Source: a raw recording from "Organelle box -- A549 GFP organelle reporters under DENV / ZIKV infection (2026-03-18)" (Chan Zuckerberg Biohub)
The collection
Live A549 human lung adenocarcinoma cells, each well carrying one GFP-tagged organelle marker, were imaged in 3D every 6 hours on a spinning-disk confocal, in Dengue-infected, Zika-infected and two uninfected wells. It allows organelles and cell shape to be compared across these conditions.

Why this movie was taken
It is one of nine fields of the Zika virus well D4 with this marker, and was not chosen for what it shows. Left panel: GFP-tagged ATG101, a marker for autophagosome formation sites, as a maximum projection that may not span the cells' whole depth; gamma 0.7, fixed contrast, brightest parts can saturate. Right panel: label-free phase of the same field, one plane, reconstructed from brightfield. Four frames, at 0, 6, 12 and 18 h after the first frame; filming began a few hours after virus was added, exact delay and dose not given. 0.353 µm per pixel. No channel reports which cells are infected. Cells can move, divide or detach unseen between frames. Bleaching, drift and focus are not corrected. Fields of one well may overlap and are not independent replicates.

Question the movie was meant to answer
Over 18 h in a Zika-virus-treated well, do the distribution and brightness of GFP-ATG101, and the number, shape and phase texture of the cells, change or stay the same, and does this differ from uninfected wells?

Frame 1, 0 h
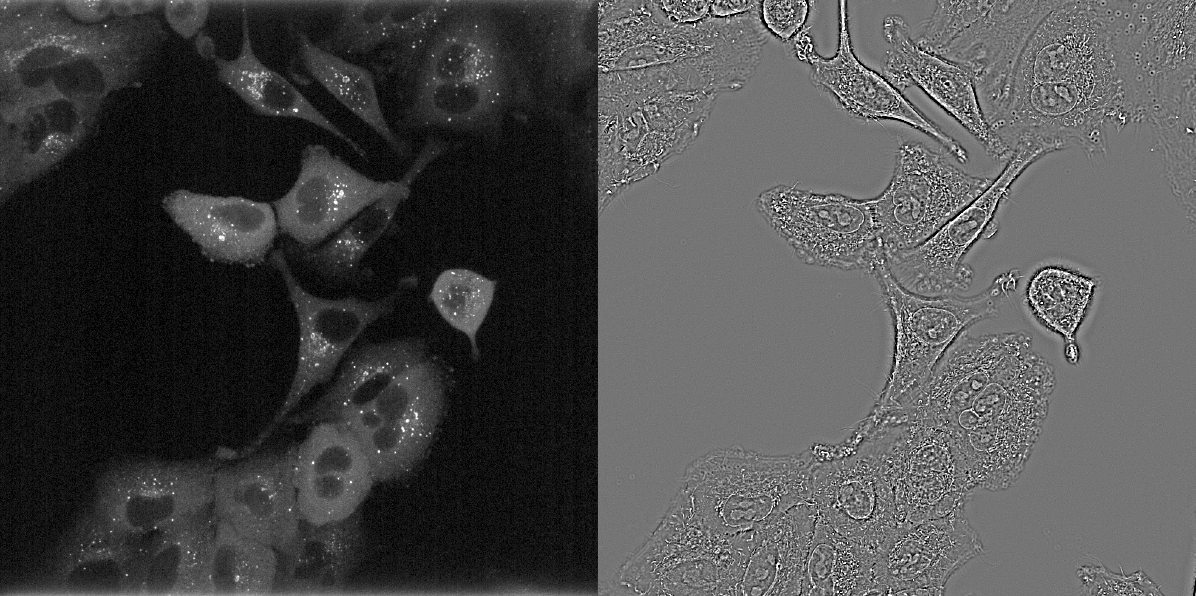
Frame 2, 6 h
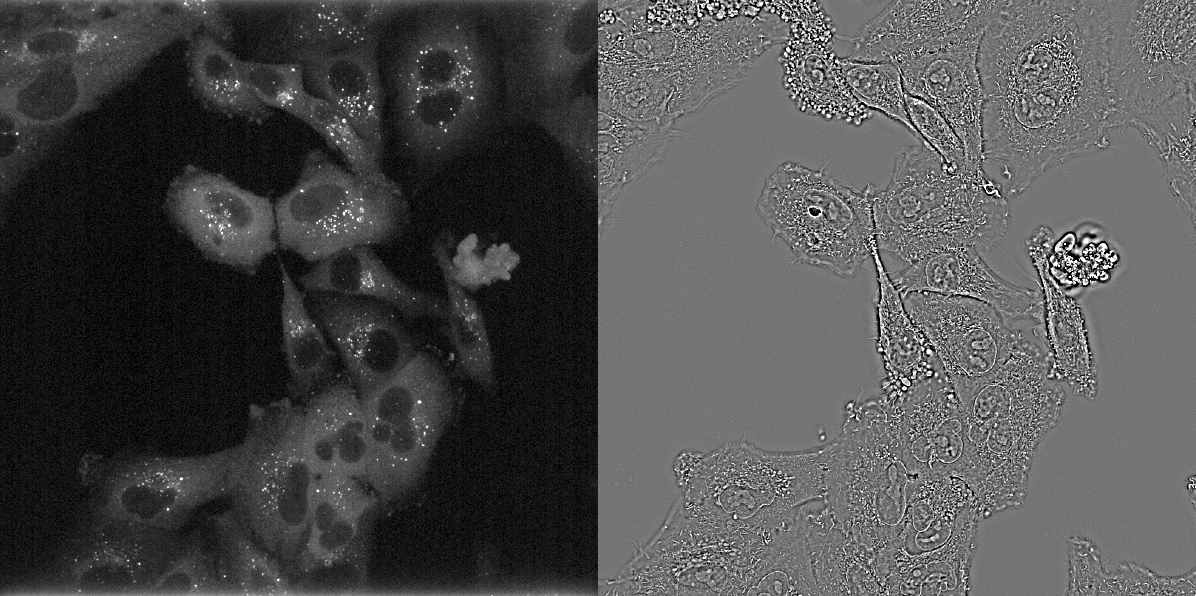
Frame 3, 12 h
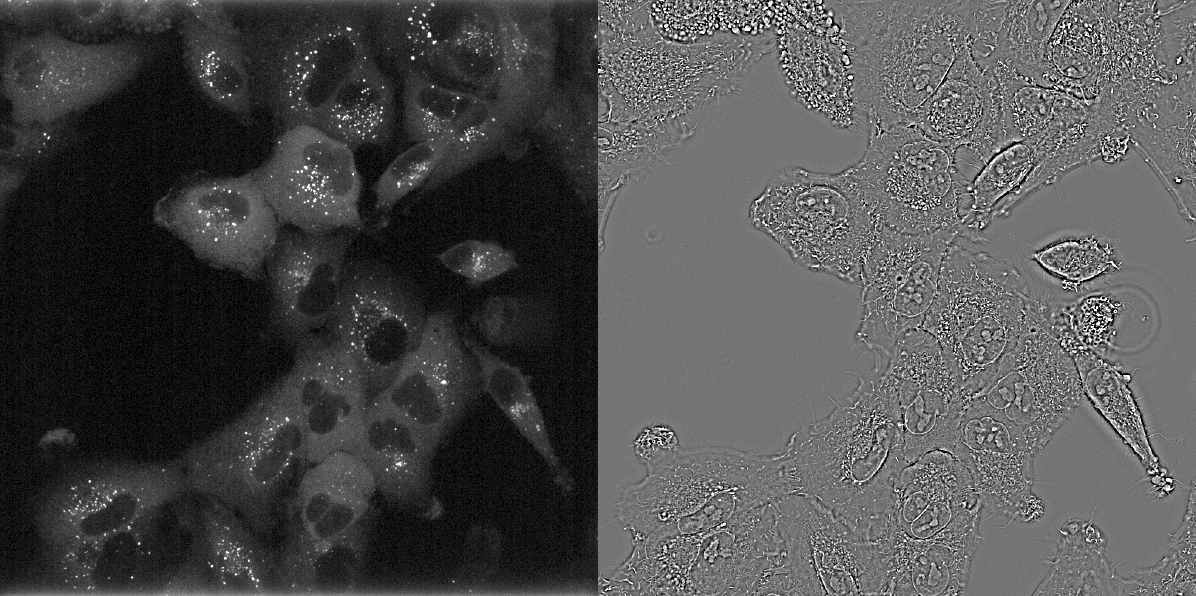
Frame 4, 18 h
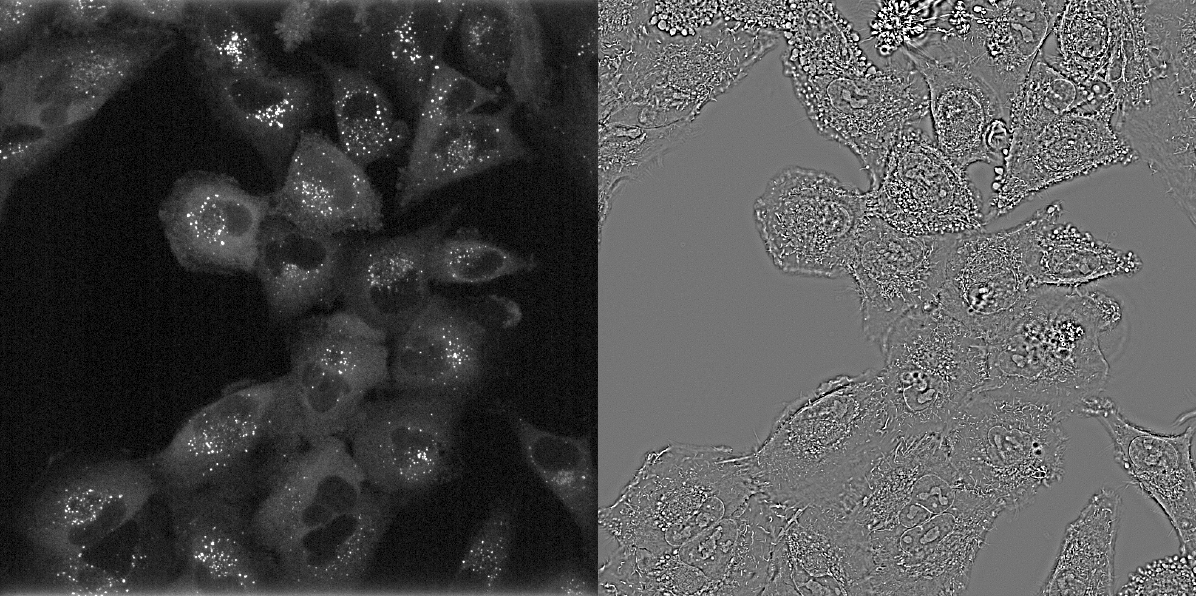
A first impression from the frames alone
ATG101 puncta rise by about two-thirds while the cytosolic pool persists, mostly between 6 and 12 h. Frames and earlier measurements: bright puncta per cell area rise from about 5.7 to 9.4 per 1000 µm², with most of the rise between 6 and 12 h and then near-levelling. A second Zika field also rises, while four uninfected fields change by only -9 to +18%. Known: ULK1-complex puncta increase with initiation and are normally short-lived. Inference: infection could raise initiation or slow disassembly, but one well, unmarked infection and a higher starting value leave a well effect possible.

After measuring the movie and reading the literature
Autophagy-start spots brighten in some cells
In one field of a Zika-treated well, spots that mark where cells begin self-digestion grew clearly stronger over 18 hours in 3 of 5 cells followed by eye, but cells followed in other virus-treated fields (1 of 8) did so no more often than uninfected ones (1 of 6), so a link to the virus is not shown.

What speaks against a virus effect comes first. Cells followed by eye strengthen their ATG101 spots no more often in other virus-treated fields (1 of 8 regions) than in uninfected fields (1 of 6). Field-level bootstrap intervals are wide and overlap. Each virus has one well, infection is unmarked, and the tests that would decide (reporter, replicate wells, inactivated virus, 3D counts) cannot be run here.

ATG101 belongs to the ULK1 complex, which gathers where autophagosomes begin. In this field the spots look stronger at 12 and 18 h. With the display gamma undone, bright spots per 1000 um2 go 8.8, 8.9, 12.4, 12.5, and a higher cut nearly returns the first reader's 5.7 to 9.4, as 5.3 to 9.0. The step is there; its size depends on the cut, from about 1.0 for all spots to 2.05 for the brightest. Correcting all spots for false positives gives about 1.1. Per area, brightness changes more than number. The upper part rises from 8.4 to 14.9, the rest only from 9.3 to 10.1.

Single cells vary. Punctate signal rises 2.2-, 2.7- and 3.4-fold in three of five followed cells of the main movie and falls in the other two. Two of the three risers also gain spots, one loses them, so 'brighter, not more' is not a rule for cells. One riser has already doubled its bright spots by 6 h, another jumps between 6 and 12 h. In two, cytosol dims as the cell spreads and area times intensity stays within about 4%, compatible with a persisting pool, though a projection is not a volume.

Could the projection have made it? Partly: flattening can bring more spots into the imaged depth. Stable spot width argues against a focus change, and one cell that spreads shows no rise, but depth was not tested.

At field level, Zika 3 and Dengue 5 end at x1.49 and x1.41, Zika 1 at x1.02 after a peak at 12 h, and the two uninfected fields at x0.77 and x0.85. That direction keeps a virus effect alive at about 30% (inference); field, well and cell variation is likelier, about 45%. Faster initiation and slower disassembly cannot be separated at six-hour spacing.

The record reports no such measurement. The nearest paper opened shows Zika raising LC3 in endothelial cells, LC3-II by 18 h; AMPK-ULK1 activation in hepatoma cells and Dengue-induced LC3 puncta in A549 are also known. I found none on ATG101 spots in flavivirus infection.

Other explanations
1. Virus exposure raises or prolongs ATG101 residence at formation sites (about 30%). For: three of four virus-treated fields x1.41-1.49 at 18 h against x0.77 and x0.85; known flavivirus autophagy. Against: overlapping bootstrap intervals, followed cells show no excess, infection unmarked. 
2. Projection, depth and flattening (about 15%). For: the projection may miss depth, and A and B spread strongly from 0 to 6 h as their bright counts rise; more puncta could enter the imaged range. Against: punctum width stable; C also spreads by 18 h, yet its punctate signal does not rise. 
3. Late lysosome-like or autofluorescent bodies (about 5%). For: some large bright bodies in Z3 and U1_2, no unlabelled control. Against: mostly small spots with no consistent phase counterpart in one plane. 
4. A change shared by all wells, such as nutrients or recovery (about 5%). Against: 0 of 2 uninfected fields rise, though growing area dilutes their counts.

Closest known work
Nearest opened: PMC5977252 (passages): Zika raises LC3-II and LC3 dots in endothelial cells, LC3-II by 18 h after infection, p62 loss from 12 h. Same: virus, rough time scale. Differs: LC3, not ATG101; other cells; population measures. 
PMC9667116 (passages): Zika activates AMPK-ULK1 in Huh7. Same: kinase of the complex containing ATG101. Differs: phosphorylation and lipophagy; no ATG101 in the passages returned. 
PMC8540618 (passages): live but not heat-inactivated Dengue raises LC3-II in A549; more LC3 puncta, shown at 36 h. Same: cell line. Differs: LC3, fixed cells, later time. 
PMC6583977 (abstract only): Junin virus raises LC3 puncta in A549. 
PMC7642411 (abstract only): coxsackievirus B3 bypasses the ULK complex. 
Left as new, if real: ATG101 spots over time in single living cells of a flavivirus-treated well. None found in checks.

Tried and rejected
Automatic nuclear counting for puncta per cell: the overlay outlined cell edges and missed nuclei, so those ratios are not used. Focus change: widths stable. Phase granules as the puncta: no consistent signal in one plane. The all-puncta count at the >8 cut: too many false positives. 'Brighter, not more' as a rule for single cells: contradicted by B and E. Limits: five-movie cap, so two of the uninfected fields and Dengue field 4 were not opened; hand-drawn regions, identity by eye at six-hour gaps, some regions holding two cells (Y).

